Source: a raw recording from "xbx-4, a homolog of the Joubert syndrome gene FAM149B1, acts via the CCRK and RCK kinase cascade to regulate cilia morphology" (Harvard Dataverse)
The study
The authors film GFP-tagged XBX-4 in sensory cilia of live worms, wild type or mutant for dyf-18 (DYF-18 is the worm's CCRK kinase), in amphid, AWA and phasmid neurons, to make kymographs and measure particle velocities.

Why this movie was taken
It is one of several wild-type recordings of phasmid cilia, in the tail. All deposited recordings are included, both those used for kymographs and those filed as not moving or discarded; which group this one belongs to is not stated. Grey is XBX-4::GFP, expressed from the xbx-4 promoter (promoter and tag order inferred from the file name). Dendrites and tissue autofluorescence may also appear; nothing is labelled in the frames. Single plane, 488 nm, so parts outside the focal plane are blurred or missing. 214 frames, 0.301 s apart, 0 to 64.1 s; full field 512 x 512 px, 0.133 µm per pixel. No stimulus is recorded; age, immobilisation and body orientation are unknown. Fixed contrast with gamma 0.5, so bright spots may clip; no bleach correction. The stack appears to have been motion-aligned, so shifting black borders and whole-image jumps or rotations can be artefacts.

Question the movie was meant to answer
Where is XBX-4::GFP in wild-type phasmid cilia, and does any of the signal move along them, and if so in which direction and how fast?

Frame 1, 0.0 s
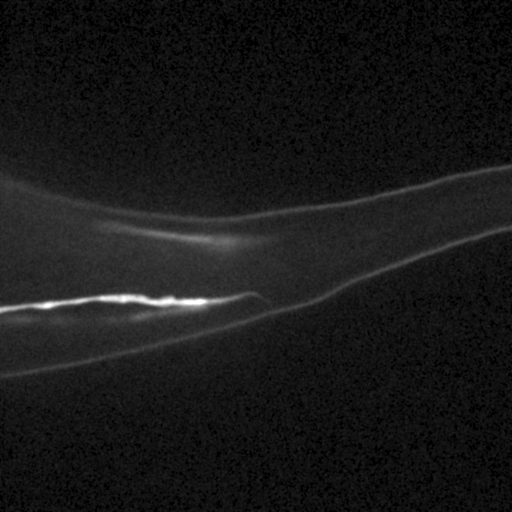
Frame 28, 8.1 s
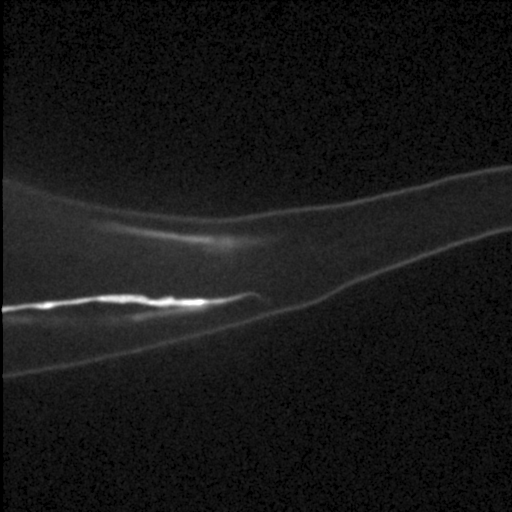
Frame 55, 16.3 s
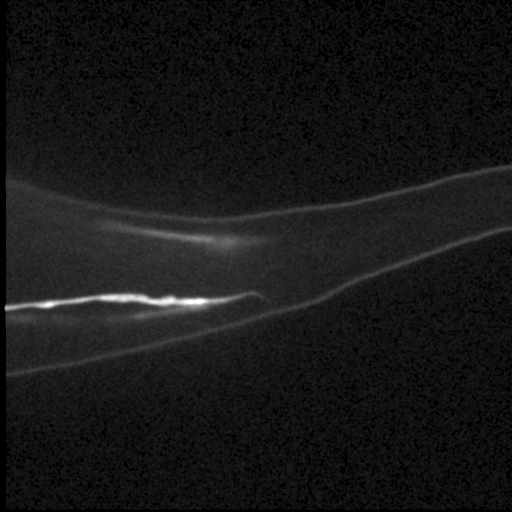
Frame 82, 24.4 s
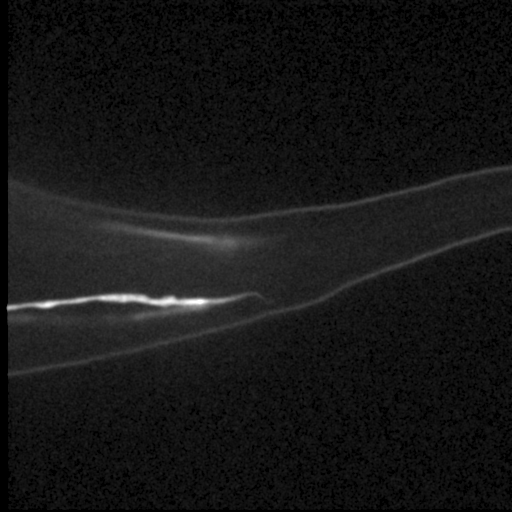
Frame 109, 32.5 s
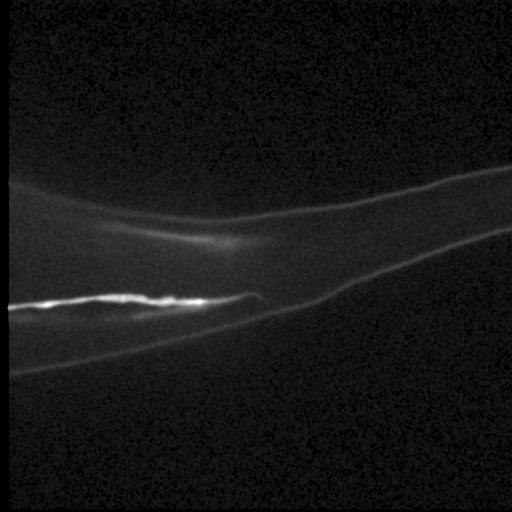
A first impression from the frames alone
An XBX-4 pulse moves toward the tip and speeds up along the presumed cilium. Measurements in the notes put this pulse at about 0.3 µm/s over the first 2 µm and about 0.7 µm/s from 2 to 4.5 µm. In other work on phasmid cilia, kinesin-II trains are slow through the transition zone and faster once OSM-3 takes over. XBX-4 as IFT cargo, passed from one motor to the other, would explain both the start point and the acceleration. The evidence is one faint pulse (the contact sheets alone do not show it), so a merger of two pulses or noise could mimic the acceleration.

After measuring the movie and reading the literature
Tip-bound XBX-4 pulse real; speed-up in one cilium
In a living worm's tail, two faint packets of the cilium protein XBX-4 moved toward the tip of one cilium, apparently faster further out, as cilium transport packets are known to do, but the speed-up did not clearly repeat in other worms and its cause was not tested.

The reader saw one faint packet of XBX-4::GFP leave the base of a presumed phasmid cilium, travel toward the tip and speed up. What decides the motor account, a motor or train marker and motor mutants, was not filmed. The speed-up itself rests on one cilium: of three tracks detected above surrogates near the base, two are slow-to-fast, both here, and the third, in wt_194, is not.

The packet itself is real. With frames re-aligned and fading removed it sits near 0.6-0.7 µm at frames 34-40 and reaches 3.5 µm at frames 62-63. A free line search ranks it above all 150 time-shifted surrogates, finds a weaker earlier packet, and finds nothing above the limit in the opposite direction. The alignment step at frame 46 is about 0.1 µm.

The fitted speed is 0.20-0.30 µm/s near the base and 0.45-0.55 further out, so the stated 0.7 is somewhat high, and beyond 3.6 µm the packet is lost. Artificial constant-speed packets often give a two- to three-fold change in ratio. Ratio and fit gain together are matched in only 1-4 % for the two packets, and in 13, 0 and 1 % for three break positions with the packet's own brightness profile. That is suggestive, not secure: the break was chosen after looking, and a pause, a merger of packets or a tilted cilium projected into one plane remain possible.

Elsewhere, tip-ward motion passes surrogates in two of three other wild-type movies: wt_194 near the base, which also has stronger base-ward hits, and wt_220 only in its outer part. wt_218 has none. One of two dyf-18 movies has one. The search would have found a 10 % packet near the base in 72-100 % of trials, but often not a 5 % one. I cannot say that the mutant differs. Among six candidate tracks covering the base, three are not slow-to-fast. Lags between positions rise with distance here and in wt_220, but some are aberrant and the velocity spectrum does not agree.

A slow start would be ordinary. In the same class of cilia, BBSome, IFT-A and IFT-B move at about 0.4 µm/s in the transition zone and then speed up after 1.1 µm (PMC11970479); kinesin-II (PMC11043347) and OCR-2 (PMC9300729) behave similarly. Carriage of XBX-4 by intraflagellar transport is the simplest account and is inferred. The deposit quantifies XBX-4 velocities, but the paper could not be read. What could be new is only XBX-4's speed by position, in one cilium. Two-colour imaging with a train marker and many pooled tracks would settle it.

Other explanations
(1) Constant speed near 0.4 µm/s bent by noise: matches P1 or P0 on ratio and gain in 0-13 % of injections depending on break and profile, but ratio alone is matched in 9-29 %, and three of six base-covering tracks elsewhere are not slow-to-fast; about 20 %. (2) Dwell at 0.6-0.7 µm in frames 34-40, then a constant run at about 0.45-0.5 µm/s: not separated by any test here; train pauses at the base are known; about 30 %, and it is one form of the main explanation. (3) Merger of two pulses near 1.4 µm, where the signal dips to about 1 %: not excluded; P0 showing the same order makes it less likely; about 12 %. (4) Steep tilt of the cilium near its base shortening the projected path: halving the speed needs about 60 degrees; cannot be tested in a single plane, and it would affect P0 and P1 alike; about 10 %. (5) Alignment step or whole-image drift: about 0.1 µm against a 3 µm track; about 2 %. (6) Random noise: P1 exceeds all 150 surrogates; under 1 % for P1, but P0 is only just above its limit. Rivals overlap and do not sum to one.

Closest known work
Nearest opened: PMC11970479 (passages): in C. elegans chemosensory (PHA/PHB) cilia, BBSome, IFT-A and IFT-B share one profile, about 0.4 µm/s in the transition zone and rising steeply after about 1.1 µm. Same place and order; differs in protein, method (single molecules) and certainty. PMC11043347 (passages): kinesin-II in phasmid cilia rises from about 0.1 to 0.35 µm/s across the transition zone and substantially after about 1 µm. PMC9300729 (passages): OCR-2 cargo, about 0.5 µm/s near the transition zone, more than 1 µm/s further out. PMC9391949 (passages): XBX-4 regulates DYF-18; it cites Satoda et al. 2022, whose title links FAM149B1 to IFT turnaround (not opened). PMC13126320 (passages): xbx-4 behaviour and expression. PMC8692433: unavailable. Left as new: only a position-dependent speed for XBX-4 itself, in one cilium, unless the unread source paper already gives it.

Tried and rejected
A velocity spectrum was dominated by frame-wide flicker at the fastest speeds; it gave 0.55-0.8 µm/s at 1.5-4.5 µm here but its bootstrap did not support faster distal speed in this movie (P 0.38, 0.25) or wt_194 (0.02, 0.11), and split in wt_220 (0.18, 0.96). My own first reading that no tracks occur in dyf-18 was wrong: the surrogate scan finds one at 0.7 µm/s about frame 277 in dyf-18_177 (score 1.43, limit 1.18), seven frames before the end and without an unusual frame-difference there. My by-eye tracks in wt_220 near the base do not pass surrogates (p 0.17). Drift rejected. The first crop fell on the cuticle. Frames 81-148 of wt_220 were excluded for a large disturbance.

